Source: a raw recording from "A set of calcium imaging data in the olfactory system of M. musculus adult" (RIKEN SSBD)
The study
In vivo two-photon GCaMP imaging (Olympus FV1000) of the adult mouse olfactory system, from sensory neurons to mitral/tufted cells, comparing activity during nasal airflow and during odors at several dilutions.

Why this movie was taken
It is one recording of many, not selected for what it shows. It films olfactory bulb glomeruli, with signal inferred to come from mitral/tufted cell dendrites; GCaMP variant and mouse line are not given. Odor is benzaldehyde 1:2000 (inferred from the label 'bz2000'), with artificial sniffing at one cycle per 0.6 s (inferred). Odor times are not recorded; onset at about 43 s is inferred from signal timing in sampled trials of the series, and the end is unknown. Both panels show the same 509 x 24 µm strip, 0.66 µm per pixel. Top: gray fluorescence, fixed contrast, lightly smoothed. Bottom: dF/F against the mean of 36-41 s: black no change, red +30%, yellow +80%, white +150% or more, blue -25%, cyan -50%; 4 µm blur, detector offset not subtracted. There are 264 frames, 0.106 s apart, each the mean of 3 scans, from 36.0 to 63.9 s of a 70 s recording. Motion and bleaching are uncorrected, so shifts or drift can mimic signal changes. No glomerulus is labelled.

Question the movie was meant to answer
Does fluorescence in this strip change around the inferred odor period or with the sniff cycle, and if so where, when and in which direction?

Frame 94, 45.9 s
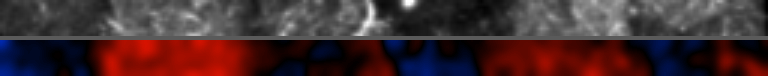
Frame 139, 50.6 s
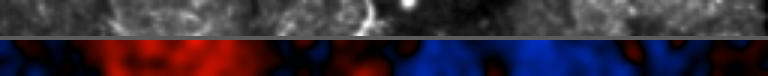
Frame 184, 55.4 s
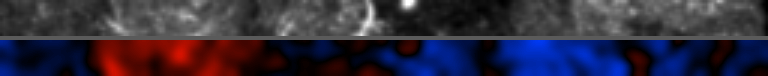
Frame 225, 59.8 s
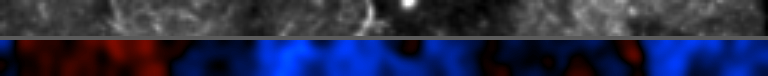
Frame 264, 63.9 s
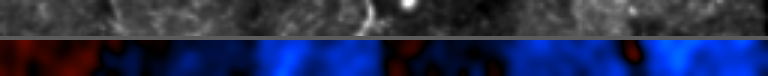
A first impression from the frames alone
A weakly labelled region loses both its level and its sniff ripple, and recovers about six seconds after the excited glomerulus switches off. The dim stretch is below its mean from about 45.5 s, stays 8-10% down with almost no ripple while neighbours pulse strongly, and returns to its mean with some ripple at 61-62.5 s. Bleaching would not reverse, and loss of neighbouring stray light would not remove the ripple while neighbours still pulse. Suppression that outlasts the apparent odor is an inference; it could come from weaker sensory input or from periglomerular or short-axon cells. The detector offset is not subtracted, so in so dim a region the true fractional drop may be larger.

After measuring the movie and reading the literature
A patch answers odor first, then goes quiet
In one recording, one dim patch of the mouse smell centre brightened before the three other responding patches at the first odor sniff, then lost brightness and most of its sniff rhythm for about 15 seconds, recovering only some five seconds after odor responses ended elsewhere.

Untested first: this is one patch in one trial. No repeat, blank, dilution, reference dye or sensory-axon recording could be examined, and odor times are unknown, so cause is inferred.

Mitral and tufted cells pulse with sniffing even without odor, at least partly because airflow drives sensory neurons (PMC7378796). The first reader said a dim stretch loses level and pulse during odor and recovers late. That is confirmed. Level falls to about -10%, stays there until about 60.6 s and reaches -1.4% by the end. Ripple falls from 3.7% to 0.5% and returns to 2.7% at its old phase. Of 42 windows of 12 um along the strip, 3 lose more than 70% of their ripple, and these same 3 are the only ones that also drop more than 5% in level; 6 adjacent windows lose more than half. 

The reader missed the start. At the first odor sniff the patch brightens by 15% (16 SD). Its half-rise, 43.51 s, is the earliest of 4 responding territories, though by only one frame over the right patch, with which it ties on a threshold test. Frame 72 shows it bright between darker neighbours. So it is excited, then quieted, rather than simply suppressed.

What speaks against a clean reading: the level loss covers only the core (36 um) while ripple loss is wider (72 um), the edges are graded, some ripple remains, and level correlates with slow y drift (r=-0.85). But at equal drift the level is -11.4% at 59.5 s and -2.1% after 62.5 s, and translation predicts under a tenth of the fall. Stray light would have kept the ripple. Bleaching would not reverse. Axial drift was not measured and may add to the level. Frame averaging, blur and excerpting cannot remove a rhythm from one patch only.

Mechanism: reduced sensory drive after early excitation fits the joint loss (about 45%). PMC8059884, the nearest paper, finds mitral/tufted suppression nearly always with reduced glutamate, and PMC4585128 places glomerular habituation in the periphery. Bulb inhibition (about 30%) is not excluded, but needs a source that outlasts the visible excitation. PMC11908152 describes decreases to odors including benzaldehyde that are not rapid adaptation.

Suppressed and adapting glomeruli are known. What remains new is the sequence in one patch: earliest response, loss of the no-odor sniff ripple, delayed joint recovery. The probable source paper could not be read and may plot this trial. I call it a new case of a known kind.

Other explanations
1. Inhibition within the bulb (periglomerular or short-axon cells), about 30%. For: the burst could recruit it. Against: the quiet outlasts G1 by about 5 s and the excitation of the adjacent G3 patch (over by about 47 s) by about 14 s, so a lasting unseen source is needed. Not separable from 2 or from sensory adaptation here.
2. Direct receptor inhibition by the odor, about 10%. For: would remove airflow drive. Against: early excitation.
3. Drift, about 10%. Against my reading: level correlates with y drift at r=-0.85, drift reaches about 0.64 native pixel, and structure correlation falls to about 0.87 in every region. For my reading: translation predicts -0.8%; at the same drift (0.25-0.26 pixel) level is -11.4% at 59.5-61 s and -2.1% after 62.5 s; most of the fall (to -8.4%) comes while drift is only 0.18 pixel. Axial drift was not measured and may add to the level.
4. Stray light from neighbours, under 5% as the cause. A baseline-fitted mixture predicts ripple 0.010 against 0.001 observed and a rise where a fall is seen. It fits only the baseline (r2 0.81), so it is a limited test. Stray light may supply the residual ripple and the late part of the burst near the edges.
5. Bleaching: does not reverse, so not the main cause.

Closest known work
All were opened in passages, not in full.
Nearest: PMC8059884. Same: suppressive mitral/tufted glomerular calcium responses (1.8% of pairs anesthetized, 21% awake), nearly always with reduced glutamate; adapting and biphasic responses and loss of respiratory coupling at higher dose or for some odors. Differs: in passages read, no early burst followed by loss of an airflow ripple that outlasts odor.
PMC11908152: two-photon mitral/tufted glomeruli, benzaldehyde included; suppression common, and modelled for highest-affinity inputs. Differs: amplitude by concentration; states that its decrease is not rapid adaptation.
PMC4585128: glomerular habituation after 30 s odor, ascribed to the periphery; recovery over minutes, of odor responses.
PMC7335155: sensory-neuron antagonism, with inhibitory responses in glomeruli. PMC6597857: artificial inhalation, suppression rare at 0.25 Hz. PMC13116878: airflow-dependent basal glomerular activity. PMC7378796, PMC4219419, PMC6397952, PMC3610170: sniff locking, adaptation, concentration change; the sequence was not seen in passages read.
Left as new: the order of events in one patch: first to respond, then loss of the no-odor sniff ripple, then delayed joint recovery.

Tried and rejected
Lateral drift, bleaching, stray light and row noise were tested and do not account for the ripple loss. 
Could processing have made it? The frames are means of 3 scans (0.106 s), so sub-frame lead times are interpolated; averaging acts equally on all columns and cannot remove a 0.6 s rhythm from one patch. The 4 um blur and light smoothing can blend edges over a few microns, not make a 36 um core. The excerpt starts at 36 s and stops at 63.9 s of 70 s, so full recovery is unseen. Offset affects the size of the percentage (-10% with the floor added back, -30% without) but not the absolute ripple ratios. The 8-bit contrast clips up to 9% of pixels in the darkest columns at black, which blunts but does not create a fall. 
My earlier wording 'abolished', 'sharp edges' and 'falls silent' is withdrawn: residual ripple is above noise and the edges are graded. The first registration run failed on a library argument and was replaced. The late fall of G2 and the process and the rise at the left edge are not interpreted.

